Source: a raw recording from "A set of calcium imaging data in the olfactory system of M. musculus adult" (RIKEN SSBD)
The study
Two-photon GCaMP imaging in living adult mice, from sensory neurons to mitral/tufted cells, comparing activity during nasal airflow (natural breathing, artificial sniffing or continuous flow) and during odors at several dilutions.

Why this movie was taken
It is one of many trials pairing an odor (acetophenone or guaiacol) with periodic or continuous airflow. This one is labelled acetophenone 1:100, periodic airflow, one artificial sniff per 0.6 s (inferred); another listed trial has the same caption. The signal is from olfactory bulb mitral/tufted cells, inferred to be dendrites in glomeruli; GCaMP variant not recorded. Both panels show the same 509 x 24 µm strip, about 0.66 µm per displayed pixel. Top: gray fluorescence. Bottom: dF/F against the mean of 47-52 s, blurred by 4 µm: black no change, red +30%, yellow +80%, white +150% or more, blue -25%, cyan -50%. The 207 frames, each the mean of 3 scans, are 0.106 s apart and cover 47.0-68.8 s of a 76 s recording. Odor onset is not recorded; about 54 s is inferred from other trials of the series. There is no breathing trace and no motion or bleaching correction; detector offset is not subtracted.

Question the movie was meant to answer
Does fluorescence along the strip change around the presumed odor time or with the sniff cycle, and if so where, when and in which direction?

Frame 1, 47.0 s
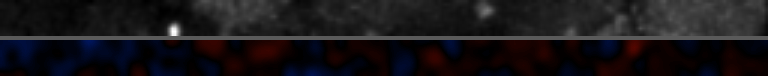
The strip crosses the input layer of the olfactory bulb, where GCaMP in mitral and tufted cells reports calcium entering their dendrites. In the mouse, sensory axons carrying the same odorant receptor converge on a glomerulus and release glutamate onto the apical tufts of these output cells. Periglomerular and short-axon cells gate that transfer, so an odor can either excite or suppress a given glomerulus. Airflow alone can also drive the pathway, because many sensory neurons respond to mechanical pressure. The trial therefore asks whether acetophenone adds to, masks or reshapes activity paced by an artificial sniff every 0.6 s, about six frames per cycle.

Two broad, finely textured brighter stretches, each roughly glomerulus-sized, are probably dendritic tufts, separated by dimmer neuropil. The small, very bright spot beside one of them could be a tufted-cell body or a thick dendrite cut across; its resting brightness may reflect indicator level as much as calcium.

The network is at its pre-odor baseline. Weak rises and falls are scattered in small patches that do not fill either presumed glomerulus, as expected from noise and minor ongoing activity in a frame belonging to the reference period. One frame cannot reveal sniff locking.

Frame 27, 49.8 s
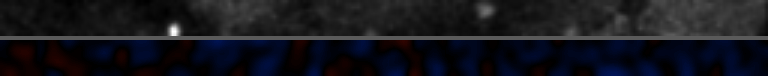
The mitral and tufted dendrites remain at their pre-odor baseline, with no sustained calcium rise or fall in either presumed glomerulus, but they already pulse weakly in time with the inferred sniff. GCaMP in both tufts crests near 47.2, 47.8, 48.4, 49.0 and 49.65 s, about 0.6 s apart, and most swings stay within 4-9% of baseline. Each pressure pulse probably excites mechanosensitive sensory neurons, and calcium partly clears before the next. In other work, about half of glomeruli receive airflow-driven sensory input, and airflow-responsive mitral cells reach about 80% of them [PMC13116878].

The dimmer stretches between the tufts pulse too, by about 2-6%, so the input is widespread rather than confined to the tufts; out-of-focus neuropil may add to it. In a trial of the same strip with continuous airflow the rhythm is absent, so it depends on pulsed flow. The tissue barely shifts sideways with the sniff, by less than 0.02 µm, although a small focus shift could still contribute.

The compact bright structure holds steady, with no visible calcium transient. An odor response should instead be large, persist over sniffs and favor particular glomeruli.

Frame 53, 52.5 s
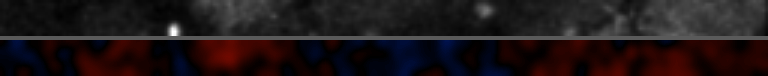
The mitral and tufted dendrites are still in their pre-odor state, and airflow keeps driving a small calcium pulse with almost every sniff. GCaMP in the two presumed glomerular tufts peaks near 50.2, 50.75, 51.35, 52.0 and 52.5 s, usually by 5-10% and nowhere by more than about 15%, with troughs of similar size between. The steady spacing of about 0.6 s fits pressure-sensitive sensory axons volleying once per sniff.

The pulses are not exclusive to the tufts: the dim stretches between them rise and fall at the same moments, only slightly less. The tufts broadly share this rhythm, though individual pulses differ. Near 50.75 s, for instance, the tuft beside the compact structure hardly rises, and the far tuft falls away about one frame earlier near 52.1 s. Their inputs probably differ somewhat in strength or duration, and noise contributes.

The compact structure stays put while the pulses occur, which argues against sideways brain movement as their cause, although slight focus shifts remain possible. Nothing persists as an odor response should.

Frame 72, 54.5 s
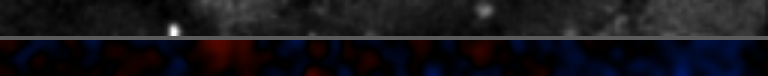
The mitral and tufted dendrites keep pulsing with the sniff around the presumed odor time, and no clear odor response has begun. Calcium in the tuft beside the compact structure peaks near 53.15, 53.8 and 54.3 s, dipping below baseline near 52.9 and 53.5 s and slightly at 54.1 s, so the interval of about 0.6 s continues. The drop seen along most of the strip at 52.8-52.9 s is one trough of this rhythm, as calcium clears between volleys.

The later peaks in that tuft grow a little, from about +5% to +9-12%, while the far tuft's pulses shrink to near baseline at 53.8 and 54.3 s and its trough at 54.0 s reaches about -8%. The two glomeruli are therefore driven unequally for two sniffs, but neither stays raised or lowered: the elevated tuft falls back at 54.1 s and is near +3% again at 54.5 s.

Acetophenone at low concentration could already be tilting the balance. Both changes lie within the pre-odor range, however, so ordinary variation in airflow-driven input is the simpler explanation.

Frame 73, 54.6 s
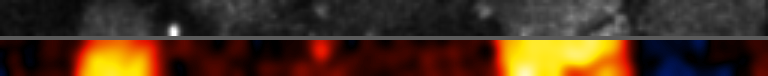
Acetophenone has very probably reached the nose: the mitral and tufted dendrites of two glomeruli flood with calcium together. From near baseline at 54.5 s, GCaMP jumps within one 0.1 s frame interval by roughly 80-100% in the larger and 65-80% in the smaller, several times the airflow-paced swings. The sharp borders enclose stretches about 50 and 90 µm wide, fitting whole glomeruli. Such an abrupt rise suggests a synchronous volley from sensory neurons during one sniff; output cells are also known to be coupled chemically and by connexin-36 gap junctions [PMC12637039], which could help sister dendrites fire together. The compact bright structure neither moves nor brightens, so a shift in focus is unlikely.

These glomeruli lie in stretches I had dismissed as dim neuropil between tufts; their low resting fluorescence hid them. The two brighter stretches I had been following barely respond. The far one's slight dip could reflect lateral inhibition, but is no larger than its pre-odor swings.

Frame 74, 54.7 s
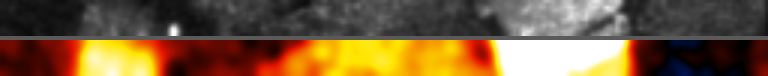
Acetophenone recruits a second wave of mitral and tufted dendrites about one frame after the first. Calcium between the two early glomeruli climbs from near baseline to roughly +60-80% over about 140 µm, while the early pair keeps rising, to about +100% or more in the smaller and beyond the +150% display limit across most of the larger. Glomeruli are known to differ in onset within a sniff; here, the later tissue probably receives less sensitive receptors that need more odor, or slower input through local excitatory cells.

A weakly responding gap separates this zone from the larger glomerulus, so spread light alone cannot explain it. Its graded, patchy edge could mean several glomeruli or tufts partly out of focus.

I wrote that both brighter stretches barely respond; part of the one beside the compact structure now does. The far one stays near or slightly below baseline, so recruitment remains selective, but inhibition is unproven.

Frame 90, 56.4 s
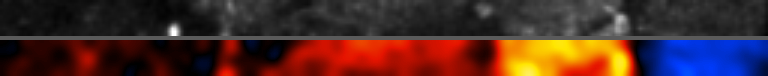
Acetophenone excitation now pulses once per sniff while fading at different rates in different glomeruli. Calcium in the middle zone of mitral and tufted dendrites reaches the +150% display limit near 54.95 s, then rebounds to about +120% at 55.6 s and only +55% at 56.2 s. These peaks, about 0.6 s apart, fit renewed sensory input with each sniff.

The smaller early glomerulus decays fastest, from about +100% at 54.7 s to +25% at the 56.1 s peak and +6% now. The larger still reaches about +140% at 56.0 s; the current +60% is a trough. Receptor adaptation and feedback inhibition of sensory terminals could explain these differences. A narrow column near the compact structure joins the first odor sniff about 0.3 s after the early glomeruli, near +60% at 54.95 s, and then holds its peaks at +65-80% without fading. Tissue beyond the smaller glomerulus pulses with it at +20-30%.

The far tuft first rises, to about +20% at 54.95 s. Its later peaks fall to near baseline by 56.1 s and its troughs deepen from about -9% to -20%. Suppression therefore builds over two to three sniffs after a brief excitation, suggesting lateral inhibition or reduced input; the compact structure's stable position argues against large movement.

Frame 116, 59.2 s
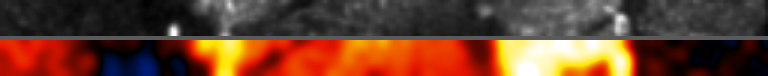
Acetophenone still drives strong excitation about 4.5 s after the first jump, now as one volley per sniff. Calcium in the larger early glomerulus peaks at about +125% or more near 56.65, 57.3, 57.9, 58.45 and 59.1 s, and falls to +45-70% in each trough, near 57.1, 57.6, 58.2 and 58.9 s. That spacing matches the inferred 0.6 s cycle. The troughs deepen and the peaks shrink slowly, fitting receptor adaptation that renewed odor only partly offsets. The middle zone fades to peaks of +30-40%, whereas the narrow column keeps +70-85% and the tissue beyond the smaller glomerulus keeps +23-29%.

The smaller glomerulus itself has been lost to excitation: its peaks sink from +15% to about baseline, and by 57.6 s its half next to the compact structure lies below baseline, reaching about -9% overall at 58.9 s. Adaptation, feedback inhibition of its sensory terminals or inhibition of its dendrites could each produce this after such a strong first response.

The far tuft swings in the same direction as the excited glomeruli, from about -20% to near or slightly above baseline with every sniff. Its swing is more than twice the pre-odor one, so acetophenone deepens the troughs without abolishing its sniff-paced input; inhibition following each brief excitation could do this.

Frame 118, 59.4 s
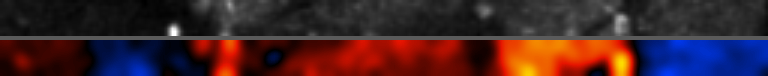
The strip enters a falling phase: calcium drops together in excited and suppressed dendrites within about 0.2 s, as one sniff's sensory volley ends and calcium clears before the next. The larger glomerulus falls from about +115% through +70% to +40%. The middle zone falls from +40% to +18%, the narrow column from about +85% to +30%, and the tissue beyond the smaller glomerulus from +27% to +7%. Excitation has not ended; the previous troughs looked the same.

The far tuft slides from just above baseline to about -16% during this decline. Its resting level probably includes airflow-driven activity, so losing that drive could take it below baseline, and delayed inhibition could deepen the drop; nothing here separates the two. The compact structure holds its position and brightness, and falls of this size recur once per sniff, so a single focus shift is not the cause.

The smaller glomerulus, which led the odor response, sinks from near baseline to about -8%. It now follows the sniff only faintly and from below its resting level, so its suppression is persisting through the odor.

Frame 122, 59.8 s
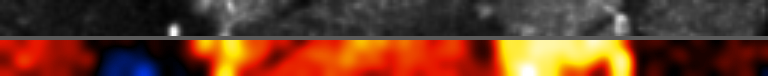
The next sensory volley arrives, and the glomeruli ignite in sequence. Calcium in the larger early glomerulus turns upward at 59.5 s, earliest and strongest in the bright process at its border (probably a thick dendrite or a tufted-cell body), while the middle zone is still at its trough. At 59.6 s the larger glomerulus passes +100%, and the narrow column and the tissue beyond the smaller glomerulus join in. Only at 59.7 s does the middle zone climb. By 59.8 s the border process is fading while the middle zone still rises, to about +38%.

The larger glomerulus leads the middle zone by about 0.1-0.2 s, as at odor onset, suggesting that each glomerulus keeps its own latency, set by receptor sensitivity or local circuitry. Such a stagger could not come from a shared optical change.

The far tuft recovers from about -17% to +8% by 59.7 s, while its excited neighbor peaks, so inhibition from that neighbor is not immediate; sniff-paced input reaches the far tuft first. The smaller glomerulus does not join: it only eases from about -10% to -3%, although it was among the first to respond at odor onset.

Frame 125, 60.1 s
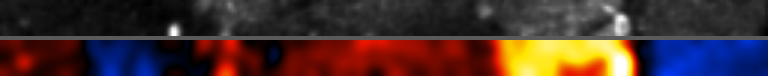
The mitral and tufted dendrites finish one sniff response and the larger glomerulus starts the next, again ahead of its neighbors. Its calcium falls from about +95% at 59.8 s to roughly +40% at 60.0 s, then rebounds to about +80% at 60.1 s, with the border process near +120%. The middle zone meanwhile keeps fading from about +38% to +16%, and the narrow column and the tissue beyond the smaller glomerulus have not clearly joined.

This repeats the order begun at 59.5 s, supporting both a 0.6 s cycle and a fixed latency for each glomerulus: lows in the larger glomerulus near 58.2, 58.9, 59.4 and 60.0 s are evenly spaced.

The far tuft peaks at 59.7 s, is already below baseline at 59.9 s and stays near -17% as its neighbor surges. Because this fall has recurred with every sniff, brief input cut short by feedback or lateral inhibition explains it better than a chance focus shift. The smaller glomerulus dips with it to about -10%.

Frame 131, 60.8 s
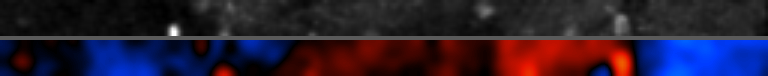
The larger glomerulus completes another sniff response, the tenth since 54.6 s, but the next expected volley does not appear. Its mitral and tufted dendrites reach about +125% at 60.25-60.4 s, then lose calcium steadily to roughly +20% by 60.8 s. The narrow column and the tissue beyond the smaller glomerulus join at 60.25 s; the middle zone peaks later, near 60.5 s, at about +35%. That repeats the latency order again.

With a 0.6 s cycle, the larger glomerulus should have turned upward by about 60.7 s; instead it and every other excited region are still falling. Ten volleys at 0.6 s make about 6 s, and a second acetophenone trial also stops after its tenth, so the odor delivery has probably ended rather than a sniff been missed.

The far tuft returns to just above baseline at 60.36 s, before the middle zone peaks, then sinks to about -23%, its lowest yet, as excitation fades. Loss of the odor volley together with lingering inhibition could explain this. The smaller glomerulus, only about -5% at the last volley, also drops to -14%: once odor-driven input stops, its suppression is exposed.

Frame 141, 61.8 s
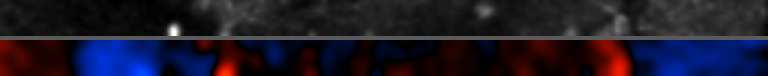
The odor-driven excitation subsides, about 6 s after it began: no full sensory volley reaches these mitral and tufted dendrites, and calcium drains from them. The larger glomerulus falls from about +20% to +5% by 61.1-61.3 s, and the middle zone settles near baseline. The larger glomerulus rebounds weakly and patchily to +12% at 61.5 s, about two inferred cycles after its last peak and on the pre-odor sniff clock. Airflow has therefore probably continued without odor.

The far tuft recovers from about -23% to -10% by 61.1-61.2 s, then stays near -10%, as neighboring excitation disappears; fading lateral inhibition or returning airflow input could lift it.

The smaller glomerulus does the opposite. It deepens to about -17% by 61.2 s and holds there, filling almost exactly the footprint that ignited at odor onset, so its suppression outlasts the odor and is confined to one glomerulus. Prolonged inhibition, reduced sensory input after adaptation or an intrinsic after-effect of strong firing could sustain it. The narrow column and border process remain raised at +5-20%, probably clearing calcium more slowly.

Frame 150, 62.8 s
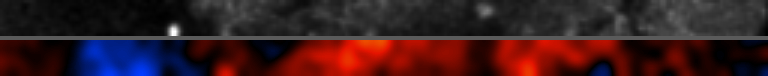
Sensory drive returns to the mitral and tufted dendrites, now weaker and distributed differently from the odor volleys. A faint rise at 62.05-62.4 s lifts the far tuft from about -12% to just below baseline and the tuft beside the compact structure to +6%; the far tuft slips back to -11% by 62.6 s. Calcium then climbs to about +12% in the larger glomerulus at 62.7 s, and at 62.8 s to about +20% there and in the middle zone, +35% in its brightest parts, as the far tuft reaches +4%.

With the rebound near 61.5 s, these rises fall on multiples of 0.6 s and on the same clock as the pre-odor pulses, so sniffing very probably continues. The larger glomerulus slightly leads again, but the middle zone now matches or exceeds it. Residual odor, or airflow input rebounding after the odor, could cause this.

The smaller glomerulus stays at about -17 to -19% throughout and shows no pulse with either rise. It has lost the airflow response it shared with the rest of the strip before odor, so its sensory input or its dendrites are probably still held down.

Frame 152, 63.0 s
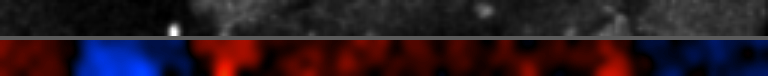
The weak volley ends and the dendrites clear calcium at once. The middle zone falls from about +20% to +8% within 0.2 s, and the larger glomerulus sinks alongside it to about +7%. So quick a fall after the peak at 62.8 s fits a brief sensory burst rather than sustained odor drive, and supports continued sniff-paced input.

The far tuft drops from just above baseline to about -4%, losing calcium with its neighbors as in earlier cycles. Shared loss of airflow input explains this more simply than inhibition driven by their activity.

Not all tissue follows. The tuft beside the compact structure instead brightens modestly to about +12%, with the narrow column near +23%, and the border process stays raised. These dendrites probably receive later input or clear calcium more slowly; their opposite direction argues against uniform dimming, though a slight focus shift could contribute. The smaller glomerulus barely changes, at about -18%.

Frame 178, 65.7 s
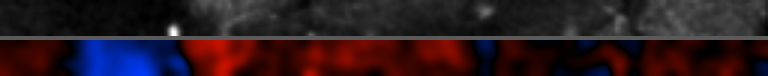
The mitral and tufted dendrites settle into weak sniff-paced activity, with no strong odor volley. The tuft beside the compact structure and its narrow column crest near 63.4, 64.05, 64.6 and 65.2 s, by about +12-18% and +24-29%, and the far tuft rises with them, from just above baseline to +5-8%. The even spacing of about 0.6 s shows that airflow input again reaches the far tuft and that its suppression is lifting. The larger glomerulus joins once with a clearer pulse, near +19% at 64.6 s.

The border process pulses too, to about +22-28% near 63.6, 64.2, 64.8 and 65.3 s, roughly 0.15 s after the tufts. During the odor it had led them, so the order has reversed. Without odor it may be driven by later, indirect input, for example through local excitatory cells; repeated rebounds fit renewed firing better than slow calcium clearance.

The smaller glomerulus remains at about -18% with hardly any pulse. In guaiacol trials of the same strip it ends near baseline and keeps pulsing, so drift of the tissue or the optics is an unlikely cause; a lasting, odor-dependent suppression fits better.

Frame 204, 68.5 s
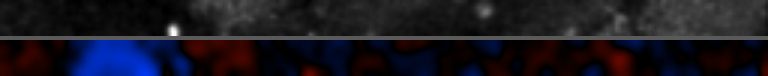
The mitral and tufted dendrites have returned to pre-odor-like behavior, rising and falling together once per sniff with no odor volley. The far tuft pulses to about +15% at 66.4 s and +10% near 67.0, 67.5 and 68.2 s, and between pulses falls to -5% at 66.2 s, about -2% at 66.7 s and near baseline after that. Its odor-period suppression has therefore lifted.

The tuft beside the compact structure, with its narrow column, keeps the same time, cresting at +12-15% near 65.8, 66.4, 67.1, 67.6 and 68.2 s and remaining slightly raised between pulses. The spacing of about 0.6 s fits continued airflow pacing on the pre-odor clock. The border process still tends to peak a little later, near +19% at 66.6 s, so it probably receives delayed input rather than firing independently.

The smaller glomerulus stays at about -17% and ignores every pulse. The suppression has lasted more than 7 s since the last odor volley, far longer than the far tuft's, and is restricted to a glomerulus that acetophenone first excited strongly. That points to a slow after-effect within this glomerulus or its sensory input more than to lateral inhibition from its neighbors.

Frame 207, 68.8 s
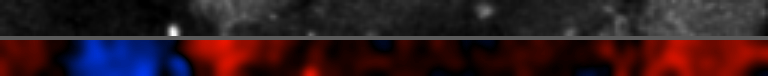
The mitral and tufted dendrites take in a fresh pulse of calcium, and its distribution again resembles the pre-odor pattern. GCaMP climbs over about 0.3 s, from baseline to about +18% in the far tuft and from +4% to +16% in the tuft beside the compact structure, with its column near +25%. The middle zone and larger glomerulus, the strongest sustained acetophenone responders, gain less than 5%.

The pulse comes one sniff after that of 68.2 s and falls where the 0.6 s clock predicts. Probably airflow is driving these tufts through pressure-sensitive sensory neurons. The far tuft's full recovery suggests that acetophenone suppressed its calcium reversibly, by inhibition or reduced input. The compact structure's steady position makes large movement unlikely, though not a slight focus shift.

The smaller glomerulus stays near -16% and takes no part in the pulse. Whether it recovers later cannot be told, because the movie ends here.

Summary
Sensory axons excite mitral and tufted dendrites glomerulus by glomerulus, and local interneurons can limit that drive. Before odor (47-54.5 s), calcium pulsed by a few percent along the strip once per 0.6 s sniff, most strongly in the two brighter tufts. At 54.6 s acetophenone very probably arrived: calcium in two previously dim glomeruli jumped about 65-100% within one frame, and the zone between them followed at 54.7 s. Ten volleys came, one per sniff, until 60.4 s. The larger glomerulus stayed strongly driven, its peaks shrinking slowly; the middle zone faded to +30-40%; the narrow column hardly faded. The smaller glomerulus faded within about 2 s, fell below baseline during the odor and held at about -17% afterward. The far tuft rose to +20% with the first odor sniff, then swung between about -20% and baseline, sank to -23% as the odor ended and recovered by about 64-65 s. Weak sniff-paced pulses continued to the end.

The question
Yes, fluorescence changes near the presumed odor time, where and in both directions. It rises abruptly at 54.6-54.7 s in two glomeruli and the zone between them, far above pre-odor swings. It falls reversibly in the far tuft, and lastingly in the smaller glomerulus.

Sniff locking is clear. Pre-odor pulses have a period of 0.60 s in both acetophenone trials with periodic airflow and are absent with continuous airflow, so pulsed flow drives them. The tissue shifts sideways by less than 0.02 µm at that rhythm; a focus shift is not fully excluded. During odor the strongest rhythm comes from odor arriving in pulses, because it persists with continuous airflow. After odor the weak pulses resume on the pre-odor clock. No breathing or odor trace exists, the detector offset makes all percentages underestimates, and the larger glomerulus exceeds the display limit early on.

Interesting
1. The smaller glomerulus is among the first to respond, then stays suppressed for at least 8 s after the last volley and loses its airflow pulses (about 4% before, 0.5% after). The same happens in the other acetophenone trial with periodic airflow, and it is similarly depressed with continuous airflow. In guaiacol trials it ends near baseline, so optical drift is unlikely. Feedback inhibition of sensory terminals, adapted input or an intrinsic after-effect are possible. Confidence is high for the suppression, low for the mechanism. Test by imaging sensory terminals alongside mitral/tufted dendrites, longer recording and local GABA-B block.

2. The larger glomerulus leads the middle zone by about 0.1-0.15 s on every odor sniff, and again in a second trial. In guaiacol trials the lag nearly vanishes, so it depends on the odor and probably on receptor sensitivity rather than fixed wiring; clipping of those strong responses limits the comparison. Other work finds glomerular input latencies spread over about 0.13 s [PMC8059884]. Confidence is moderate. Test with faster scanning and several dilutions: a sensitivity difference should shorten the lag at higher concentrations.

3. Acetophenone does not simply mask the far tuft's airflow response: its sniff-paced swing more than doubles during odor while its mean falls. With continuous airflow it is suppressed more steadily, to about -19%, so loss of pressure pulses cannot be the whole cause. Lateral inhibition after each volley, or reduced glutamate input, remain open; in other work suppressed mitral/tufted calcium was nearly always accompanied by suppressed glutamate input [PMC8059884]. Confidence is moderate for the effect, low for the mechanism. Test by imaging glutamate and calcium together with airflow alone and with odor, then blocking local inhibition.

